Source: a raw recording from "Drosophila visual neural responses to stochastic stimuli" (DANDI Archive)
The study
The authors manipulate ion channel expression in single cell types of the fruit fly motion-detection circuit and ask how the timing of excitatory and inhibitory inputs relates to the speed tuning of the direction-selective T4 and T5 cells. Mi1 is an excitatory medulla input to T4, which detects moving light edges.

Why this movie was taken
It is one of many two-photon recordings collected to measure how individual cell types respond to visual stimuli, here in a living female fly with RNAi against the glutamate-gated chloride channel GluCl in Mi1. Mi1 neurons in the optic lobe express GCaMP6f (grey, brighter when calcium rises). One fluorescence panel. The clip is a 59.69 s excerpt, raw frames 6879-7658 of 11576, 4 averaged per frame (195 frames, about 0.31 s apart, taking the stated 13 Hz as correct; the series header says 3 Hz). Stored frames appear already motion-corrected; 139 raw frames shifted by over 8 px were moved back, leaving black margins and possible jumps. Smoothed by 1 px, fixed contrast, no bleaching correction. What was shown during the clip is not stored; horizontal stripes or uniform flicker are probably stray stimulus light. Scale not recorded; orientation may be rotated or mirrored. No label names individual structures. The excerpt was not chosen for its content.

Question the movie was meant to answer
Does calcium in Mi1 neurons with GluCl RNAi change over time while the fly views visual stimuli, and if so where and how fast?

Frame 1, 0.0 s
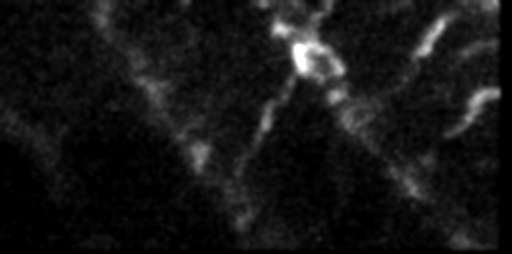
Mi1 neurons are columnar cells of the medulla, the second optic-lobe neuropil, with roughly one per visual column. From other work, each has a cell body outside the neuropil and a neurite that branches in layers M1 and M5 and ends in M9–M10, where it excites T4. Mi1's main input, L1, releases glutamate in the dark. Through GluCl this inhibits Mi1, so a light increment that reduces L1 release depolarizes Mi1 and raises its calcium. RNAi against GluCl should weaken that synapse, but not necessarily the response: Mi1-specific loss of GluClα left light responses intact, although loss throughout the brain abolished them [PMC6845231]. The clip asks whether calcium still changes, where and how fast.

Here GCaMP6f outlines roughly parallel, faint bands, probably layers of Mi1 arbors, and thin neurites crossing between them. One beaded neurite runs from the brightest structure toward the neighbouring band, as expected of an Mi1 axon linking layers. That bright, dark-centred ring lies along a band, so it may be a looped arbor, although a cell body with a GCaMP-poor nucleus would look similar. Other neurite segments are bright on the far side of this band, while most arbors are dim. One frame cannot separate high calcium from strong expression or better focus, so this is only a starting level, not evidence of a response.

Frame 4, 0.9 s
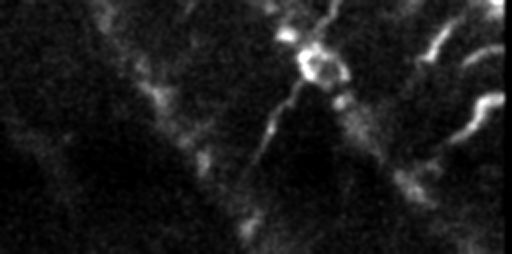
The Mi1 arbors show no clear calcium response across the layers in this first second. The ring and the beaded neurite below it do not brighten; that neurite looks thinner, and its bead is no brighter. The bands stay faint, with only small patches varying.

The neurites on the far side of the ring's band do change: by 0.9 s a curved segment that was barely visible is distinct, and the bent one beside it is brighter. GCaMP6f can rise within about 0.3 s, so a calcium increase in these processes is possible. However, they also become narrower and sharper, the upper segment dims at 0.6 s before recovering, and the whole tissue shifts slightly. Brain movement in the living fly, which brings thin neurites in and out of the focal plane or blurs them less, is therefore probably a large part of it. A calcium signal would need to persist, or recur, without this sharpening.

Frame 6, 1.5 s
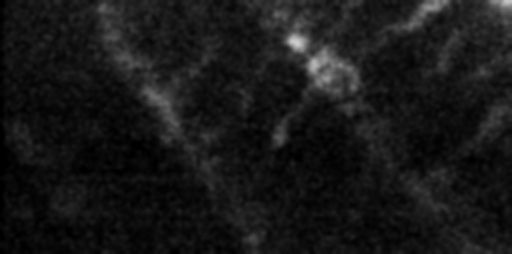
The fly's brain has probably moved along the depth axis, so the imaging plane now cuts the Mi1 arbors at a different level; this is not a convincing calcium event. The far-side neurites that sharpened by 0.9 s broaden and dim at 1.2 s and are nearly gone at 1.5 s. GCaMP6f can fall this fast, but a falling signal would not reshape the cells. Here the process entering the ring from the far side disappears, another slanting neurite appears nearby, and the beaded axon-like neurite is cut short just past its bead.

The ring also dims and its dark centre fills with mottled signal, as expected if the plane now grazes a rounded, hollow structure. That does not decide between a looped arbor and a cell body. The neighbouring band keeps a similar overall brightness, though different parts of it are in view.

The earlier far-side brightening did not persist, which weakens the calcium reading.

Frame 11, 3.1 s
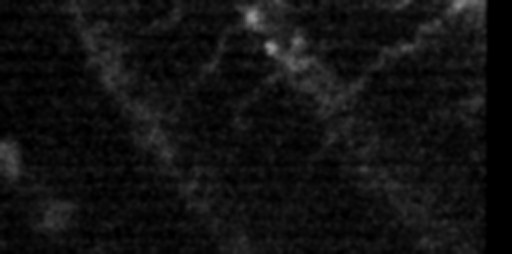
The fly's brain keeps moving, so the imaging plane passes through neighbouring Mi1 columns in turn; no calcium response can be separated from this. The ring breaks into patches by 1.8–2.2 s and then fades into a diffuse band with a few bright spots. A curved neurite linking the two bands is distinct at 2.2 s and lost in blur at 2.5 s, and other linking segments are in view by 2.8 s. Calcium can change this fast, but it would not swap one axon for another. Jumps after 2.5 s, exposed by the black margins, agree with motion.

The changing sections do show Mi1 anatomy. The far-side neurite now joins the band near where the ring was, and thin axons leave the band's other side. This favours the ring being a layer arbor over a cell body, without proving it.

Stray-light stripes first appear at about 2.5–2.8 s, so the stimulus screen probably changed here. Both Mi1 bands are dimmer at 3.1 s rather than brighter, but with the plane moving this is weak evidence for falling calcium, and a light response could be hidden.

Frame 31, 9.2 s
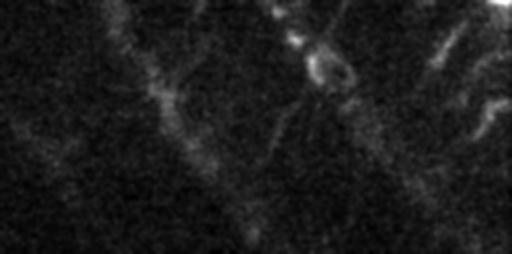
One Mi1 terminal probably gains calcium while the plane holds still, and then the fly's brain drifts back toward its starting depth. From 3.1 to 6.2 s the plane stays near the displaced level, with the ring's band in patches. Beyond the second band, one rounded patch, perhaps an Mi1 terminal in M9–M10, brightens about 2.5-fold between 3.1 and 5.5 s and stays bright to 6.2 s. Its neighbouring terminal hardly changes, and the M1 spots and axons keep nearly the same shapes, so calcium in one column explains this better than refocusing. The patch lies partly outside the field, which leaves some doubt. Its fading from 6.5 s is harder to read, because the brain jumps at that moment and then moves back.

The ring starts to re-form at 8.3 s and is clear at 9.2 s, with bent far-side neurites and a linking axon below it. This recovery supports motion, rather than falling calcium, as the cause of the earlier fading.

Stray-light stripes last until about 7.7 s, roughly five seconds in all, so the terminal rises while they are present. That would suit a light response, but M1 and M5 show no matching rise.

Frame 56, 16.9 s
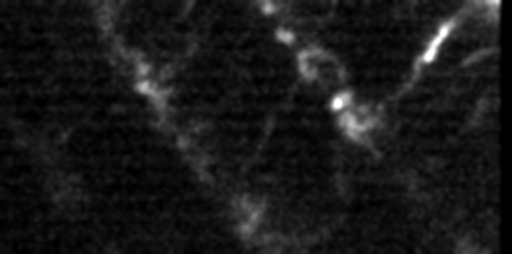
Two Mi1 columns appear in turn, probably by a mixture of calcium change and brain movement. In one, the bent neurite, the M1 arbor it joins farther along and another far-side neurite brighten together at 10.5–11.1 s, then fade by 12 s. The ring and M1 bead rise only slightly. Rise and fall in about a second fit either GCaMP6f or a passing plane.

In the other, the far-side neurite brightens about threefold between 15.7 and 16.9 s and can be followed by a thin process to a newly distinct arbor and bright bead beside the ring, which brighten over the same second. The ring and its upper bead change little. A calcium rise confined to this column could contribute, and its steady climb suits that, but the blur and sideways shift near 16 s and the newly resolved branches still favour refocusing.

Neurites entering from the far side suggest that side faces the cell bodies, so the ring's band is probably M1 and the next M5.

Stray-light stripes return at about 12.6–13.2 s, some ten seconds after their first appearance, which suggests a repeating stimulus. No layer rises with them, and the column's rise comes about three seconds later, giving no secure stimulus response.

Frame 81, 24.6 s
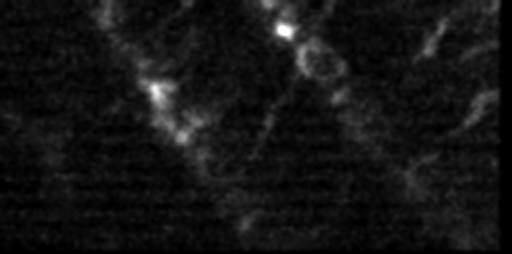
Mi1 processes show the best candidate for a shared calcium rise so far. Between 20.0 and 21.2 s both layers brighten and keep nearly the same shapes. The M1 bead, an M5 patch and a far-side neurite peak at 20.3 s, and the ring and its axon at 20.9–21.2 s. M5 roughly doubles, so the rise is not confined to M1. By 22.2 s most have dimmed, with ring and axon still in view. This fits GCaMP6f reporting a brief depolarization, as expected if Mi1 stays active after losing GluCl. The frame at 19.7 s is blurred, so part of the apparent rise is recovery of focus, and stray-light stripes had stopped at 17.8 s.

The column that appeared at 16.9 s stays bright for about 4 s, so it was not a momentary jump. Its neurite, arbor and bead then dim together from about 21 s, probably from falling calcium, refocusing or both.

The stripes return at about 22.8 s. The M1 bead brightens from that moment, doubling by 24 s, and the branched M5 patch follows, peaking at 24.6 s, while the ring and other neurites do not. This is the first local rise timed with a stimulus change, perhaps a light response in one column, although the bead did not rise at the previous return of the stripes.

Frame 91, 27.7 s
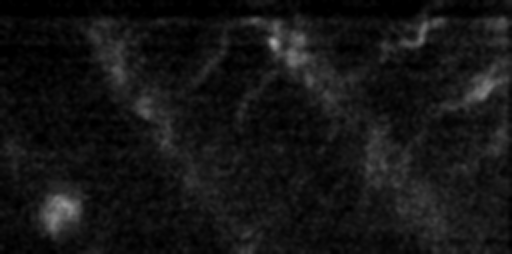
The Mi1 branches in M5 probably lose calcium first, and then the fly's brain moves to another depth. The ring, linking axon and far-side neurites blur at 25.2 s but return at 25.5 s almost as they were at 24.6 s, so these two moments can be compared. Between them the branched M5 patch dims markedly, while the M1 bead stays bright and the ring brightens slightly. A fall limited to M5 fits GCaMP6f decaying after local or single-column activity, although a slight tilt of the tissue could also dim one layer. The bead fades soon after, from 25.8 s, and since it was near the display limit its lag may be shorter than it looks.

From 27.1 s the ring dissolves into patches, and by 27.7 s two linking axons and differently bent far-side neurites are in view, with a jump exposing a black margin. A rounded patch beyond M5, probably an Mi1 terminal in M9–M10, becomes bright during this shift. It is not the terminal that was bright during the first displacement but its neighbour, which was dim then, while the earlier one is now dim. A return to the same plane alone would not swap them, so the two columns probably differ in calcium between visits.

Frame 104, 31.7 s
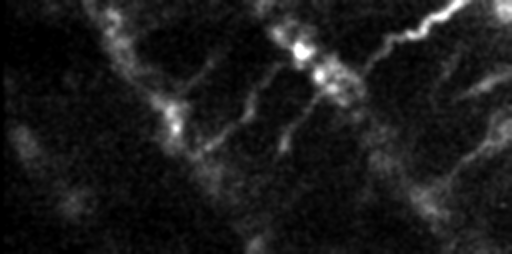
One Mi1 terminal in M9–M10 probably loses calcium while the plane stays put, and then the fly's brain returns toward its starting depth. From 27.7 to 30.8 s the displaced view is held: M1 arbors appear as a cup of two bright spots that dims at 29.5 s and recovers, without a sustained rise. The probable terminal stays bright to about 29.2 s and falls to half by 30.2 s, before the return begins, while the cup and axons are still there. Its decay therefore suits falling calcium better than refocusing, though depth wavers slightly.

The far-side neurite brightens sharply by 31.1 s along much the same kinked path, and M1 beads and an M5 patch follow by 31.7 s. Calcium could contribute to this broad rise. However, L1 contacts Mi1 in M1 and M5, so a neurite leading its arbors is more easily explained by the plane reaching them in turn, as is the reappearing beaded axon.

One linking axon can now be followed from M1 to M5, strengthening the view that these bands are layers of the same columnar cells. Stray-light stripes are absent from about 28 s, so the broad rise does not begin with them.

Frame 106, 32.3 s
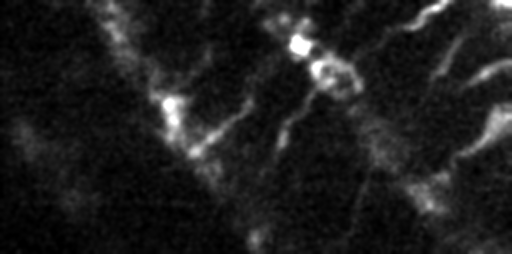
Mi1 arbors in both layers are very bright as the fly's brain settles, so high calcium is probably mixed with refocusing. The ring and the axon below it brighten to a peak at 32.0 s, higher than at any time since the first second, and the M5 patch and hooked neurite keep brightening to 32.3 s, while the M1 bead sits at the display limit. A depolarization shared by several columns would do this. The plane is still sliding, though, because parts of one cell change in opposite directions: the axon followed from M1 to M5 at 31.7 s fades in its upper half while its lower half and M5 end brighten, and the far-side neurite loses its thin stretch into M1. The ring also regains its dark centre, and a fine new axon appears below M1 farther along.

On the far side, the hooked process at the edge of view changes from a dim rim around a dark centre, tapering into a neurite, to a filled, brighter wedge. This may be an Mi1 cell body, cut first through its GCaMP-poor nucleus, or simply the neurite's bend. A soma would strengthen the view that cell bodies lie on this side, with M1 nearest. The probable M9–M10 terminals remain faint.

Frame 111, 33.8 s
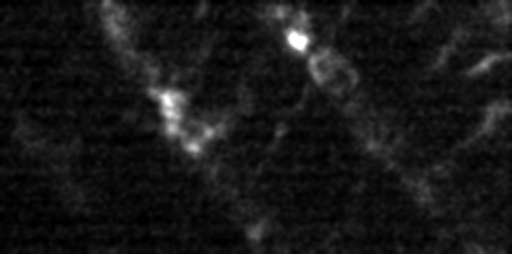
Mi1 columns now diverge, and the clearest change is a loss of calcium in M1. The axon below the ring dims steadily from 32.3 s and the ring from 33.2 s, both to half or less by 33.8 s, with little change in outline; the hooked neurite and its M1 patch fall over the same second and a half. A decline at this speed, in a view that otherwise stays similar, fits GCaMP6f decaying after the bright state at 32 s. The adjacent M1 bead stays at the display limit, and the M5 patch dips at 33.2 s and recovers by 33.5 s, its lower fork becoming more distinct. The axon traced at 31.7 s runs from this patch toward the bead, so the two may belong to one neuron whose calcium stays high while other columns lose theirs.

Brain movement still contributes: one curved far-side neurite nearly vanishes at 33.2 s and returns, and the hooked process narrows as it fades, as if the plane slides off its widest part.

Stray-light stripes return at about 32.3–32.9 s, so the fall begins near a stimulus change. Its direction is opposite to a light-on rise, and no layer brightens as a whole, so it cannot be assigned to the stimulus.

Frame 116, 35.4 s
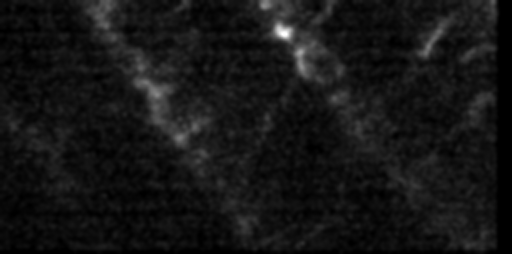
The Mi1 branches in M5 probably lose calcium while the M1 bead stays bright. The M5 patch dims in steps from 33.8 to 35.4 s but keeps its forked outline, a decline over about 1.5 s that suits GCaMP6f decay as depolarization ends. The bead remains very bright through 35.1 s and shrinks only at 35.4 s. The same order, M5 before the bead, appeared after 24.6 s. If both belong to one neuron, its compartments may clear calcium at different rates, but the bead is near the display limit, which could hide an early fall.

Brain movement is still mixed in. The ring blurs into fragments at 34.5 s and re-forms by 35.4 s with one rim brighter, and one far-side neurite sharpens as the probable soma's hooked neurite fades. The ring's return makes a large depth change less likely as the cause of M5's dimming, though tilt could dim that layer. No layer-wide response appears.

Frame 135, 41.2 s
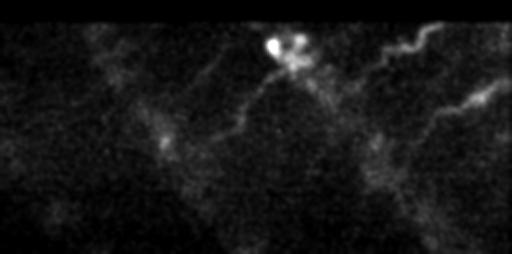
Several Mi1 columns probably gain calcium, and then the fly's brain moves to another depth. A neurite entering the ring from the far side brightens about threefold between 36.3 and 37.2 s and stays bright for about two seconds, along an unchanged path; the ring's near rim is bright too, so this column is a good calcium candidate. The hooked far-side neurite brightens from 35.4 to 37.2 s and peaks near 39.1 s. The M1 patch it points toward strengthens at 38.2–39.1 s, while another neurite close by is dimmer at 39.1 than at 37.2 s. Neurite and patch probably belong to one neuron, so a rise over a few seconds fits GCaMP6f reporting depolarization there, though refocusing may add to it.

The ring and bead also brighten at 37.2 and 39.1 s, with softer, dimmer outlines between. This repeats the shared pattern of 20–21 s, but the blur at 38.2 s makes depth wobble a strong alternative. Stray-light stripes stop at 37.8 s, between the two peaks, and M5 barely follows, so no stimulus response is secure.

By 41.2 s motion dominates: M1 shows a cup of bright spots, as at 27.7–30.8 s, with a curved axon running toward M5 and two kinked neurites approaching M1. The brain probably returned to that displaced depth.

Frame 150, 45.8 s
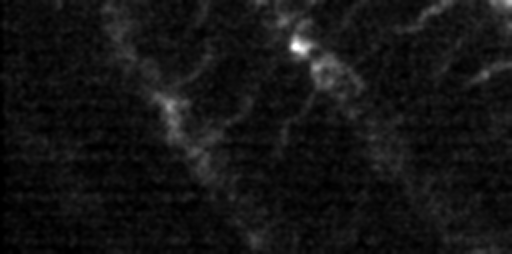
The fly's brain holds near its displaced depth until 44.9 s, then shifts, so Mi1 arbors can be compared within one plane and with earlier visits to it. The M1 cup is near the display limit through 43.7 s, brighter than during either earlier displacement, although the same curved axon and kinked neurite are in view. Higher calcium in this column is therefore likely, with a small depth difference as the alternative. At 44.0–44.3 s one spot fades into diffuse signal and the other shrinks, and both remain weaker at 44.9 s. Falling calcium in this arbor would fit, but the blurred axon at 44.3 s makes a small drift as likely.

Both probable M9–M10 terminals stay dim. The one that was bright at 27.7 s flickers up at 41.8 s to less than half that level and is nearly lost by 44.3 s. In closely matching views each terminal has thus been bright on a different visit, or not at all, which favours calcium over refocusing as the cause.

Stray-light stripes return at 42.5–42.8 s without a shared rise. At 45.8 s a bright M1 bead, a mesh-like arbor with its own axon and a forked M5 patch replace the cup. M5 looks brighter, but different branches are in focus, so this is probably a partial return toward the starting depth.

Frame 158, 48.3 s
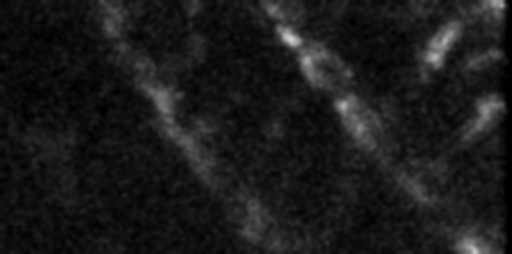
The fly's brain probably keeps sliding back toward its starting depth, bringing one Mi1 column into focus from its far-side neurite to its M1 arbor. The neurite brightens steadily from 46.2 to 47.4 s and stays bright at 48.0 s, when a thin process leads from it toward M1. There, a spot just past the ring appears by 46.8 s and grows into a bright patch by 48.0–48.3 s. This resembles the neurite-to-arbor view at 16.9 s. Calcium may be rising in this column, but the neurite again leads the arbor that receives L1 input, and the probable soma widens from a faint smear into a tapering wedge, so refocusing explains more.

The M1 bead dims as this happens, and M5 shows no matching rise, which argues against a shared response. Stray-light stripes fade by 48.0 s, so a stimulus change cannot be excluded. By 48.3 s the neurite is broad and doubled and the axon below the ring is lost, probably from movement within the averaged frames.

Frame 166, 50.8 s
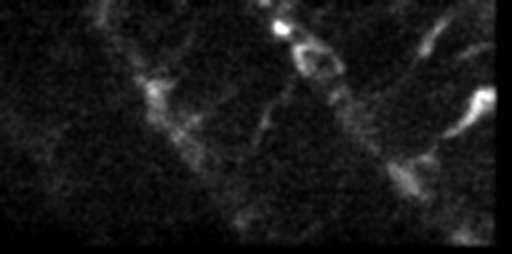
Two neighbouring Mi1 columns change in opposite directions, with one probably losing calcium, or focus, as the next gains. In the first, the far-side neurite sharpens and peaks at 49.2 s, when its thin stretch reaches the M1 patch past the ring. By 49.8 s neurite and patch have both dimmed, and they stay weak. In the second, the hooked neurite holds fairly steady through 49.8 s, then is much brighter at 50.8 s, now joined by a fine process to the small M1 loop and its brighter patch. The same neurite and patch strengthened together before 39.4 s, which supports their belonging to one neuron.

A moving stimulus could activate columns in turn, but a tilting plane would also reveal them in turn, and the hooked process thickens as it brightens. Movement doubles its outline at 50.5 s. The ring also brightens late, while the bead and forked M5 patch, brighter by 49.5 s, show no matching late rise. The axon below the ring returns at 48.6 s, confirming that blur hid it at 48.3 s.

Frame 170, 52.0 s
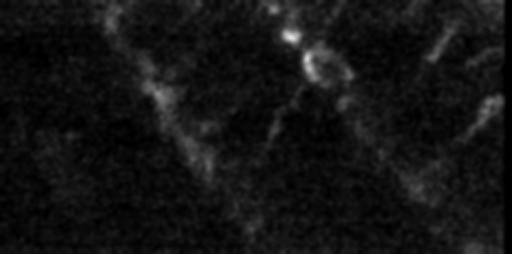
The Mi1 column with the hooked neurite probably loses calcium, ending the rise seen at 50.8 s, while the brain wobbles in depth. The neurite dims most between 50.8 and 51.4 s, and its M1 patch and small loop fade with it. The ring and the axon below it blur meanwhile, so part of this early loss is refocusing. By 52.0 s, though, both are distinct again and another far-side neurite has sharpened, yet the hooked neurite and patch stay dim. A rise and fall within about 2 s fits GCaMP6f following a brief depolarization. The neurite's paired rims and lost link to M1 nevertheless show that its section has changed, so tilt remains possible.

The M1 bead and forked M5 patch also weaken, mostly after 51.4 s, while the ring keeps one bright rim. This is therefore not a uniform drop across Mi1 cells. The background haze falls slightly too, but no stimulus response is secure.

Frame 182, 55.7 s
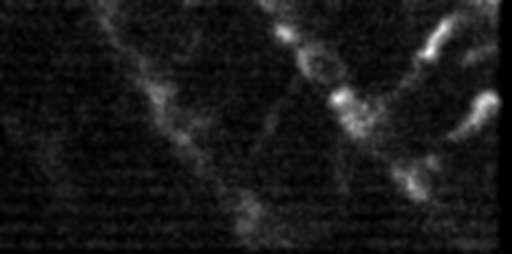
Two neighbouring Mi1 columns probably gain calcium together, where at 50.8 s they changed in opposite directions. Between 52.6 and 52.9 s, the hooked neurite and the far-side neurite leading to the M1 patch past the ring both double in brightness along nearly the same paths. The hooked neurite's M1 patch doubles with it in the same step, while the patch past the ring climbs for about two seconds more. Both neurites stay mostly bright to 55.7 s, when the M1 arbors are also strong. A sustained depolarization fits; so does a plane settling onto these columns, because L1 contacts Mi1 in M1 and M5, yet one neurite leads its arbor. The hooked neurite and its patch dip at 54.2–54.5 s as the thin stretch into M1 blurs.

Stray-light stripes return at 52.6–52.9 s, just as this rise begins, and the M1 bead and M5 fork brighten over the next one to two seconds, as they did when the stripes returned at 22.8 s, then weaken. A light response limited to some columns is therefore possible. It is not secure: these two columns did not rise at the three earlier returns that could be compared at this depth, and the ring dims and its axon fades meanwhile.

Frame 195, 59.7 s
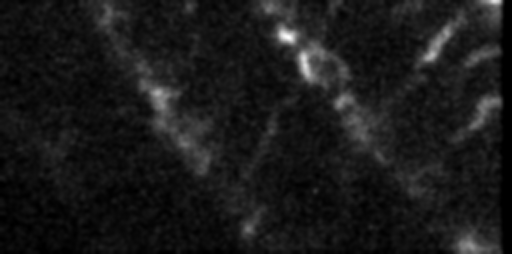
The two neighbouring Mi1 columns probably lose calcium one after the other, ending the rise that began at 52.9 s. In the hooked neurite's column the M1 patch weakens first, from 56.9 s, and the neurite follows from 58.2 s. A fall led by M1, where L1 contacts Mi1, suits calcium, though a drifting plane could also do this. In the other column the M1 patch past the ring and its neurite stay bright together to 57.8 s, weaken a little, and drop only at 59.1 s.

The ring and its axon brighten meanwhile, from about 56.3 s to a peak at 57.8–58.2 s, and another M1 arbor farther along brightens, so the change is again column-specific.

Brain movement then intrudes, doubling outlines at 58.5 s and blurring every process at 59.1 s. By 59.7 s the ring, M1 bead and axon are sharp again, yet both neurites and their M1 patches remain dimmer than before, so blur alone cannot explain the loss; altered depth or tilt still could.

Stray-light stripes stop at 57.8 s, about five seconds after they began. The hooked neurite's final fall follows closely, but its patch and the ring began changing earlier, so no visual response is secure.

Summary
Mi1 neurons carry light-increment signals from M1 and M5 to T4 in M9–M10. L1 glutamate inhibits Mi1 through GluCl, so light relieves that inhibition and raises calcium. Here RNAi targets GluCl in Mi1, which in earlier work left responses to light flashes intact [PMC6845231]. GCaMP6f showed probable M1 and M5 arbors, linking axons, far-side neurites and probable M9–M10 terminals.

The brain's movement caused much of the change. A displaced section appeared at about 2–8 s, 27–31 s and 41–45 s, and familiar processes returned afterward. Between shifts, calcium probably changed locally. In the displaced section, one M9–M10 terminal brightened about 2.5-fold at 3.1–5.5 s, its neighbour was bright instead at 27.7–29.2 s, and neither was at 41–45 s. M1 and M5 both brightened at 20–21 s, and again around 32 s before most M1 processes dimmed by 33.8 s. Two neighbouring columns brightened from 52.9 s. At 59.7 s the ring and its axon were dimmer than at 0.0 s; calcium, bleaching or depth could explain that.

Stray-light stripes were regular: about five seconds on and five off, starting near 2.5, 12.6, 22.8, 32.6, 42.5 and 52.6 s. The fly was therefore probably shown a repeating stimulus, perhaps full-field flashes.

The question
Partly. Mi1 fluorescence changes over about 0.3 to 4 s in all three layers, linking axons and far-side neurites, often in one or a few columns. The best calcium candidates, where outlines change little, are the terminals at 3.1–5.5 and 29.2–30.2 s, then 20.0–22.2 s, 22.8–25.5 s, 32.3–35.4 s and 52.6–57.8 s. They suggest that Mi1 remains active despite GluCl RNAi, but none excludes a small depth change or tilt. No rise across the layers follows the ten-second cycle. In other flies of this dataset, including one of two others with the same RNAi, Mi1 brightness does follow such a cycle, by about 1.8- to 2.4-fold, so a response this large should have been detectable; a weaker one could be hidden by motion. Without a stimulus record, knockdown measurement or control flies, the movie cannot show the effect of RNAi.

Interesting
1. Each M9–M10 terminal was bright on a different visit to nearly the same section, and one rose while stripes were present. Single columns may be driven separately, by the stimulus or spontaneously. Confidence is moderate for calcium and low for a visual cause, since one terminal is cut by the field edge. Volumetric imaging with a calcium-insensitive red marker would test this.

2. The M1 bead and M5 patch rose within about two seconds of stripe onset at 22.8 and 52.6 s, but the bead fell after 12.6 s, and both were already bright at 32.6 s. The ring was dimmer on average after all four onsets compared at this depth and brighter after all four offsets, opposite to a light-on response. Columns might differ in sign, or motion may mimic this. Confidence is low. Timed flashes with red-marker correction, in RNAi and control flies, would decide.

3. The M5 patch twice dimmed before the M1 bead, at 24.6–25.8 s and 33.8–35.4 s. Mi1 compartments might clear calcium at different rates, or receive different inputs. Confidence is low: cell identity is unproven, and the bead nears the display limit, which hides an early fall. Imaging one labelled Mi1 without saturation would test this.

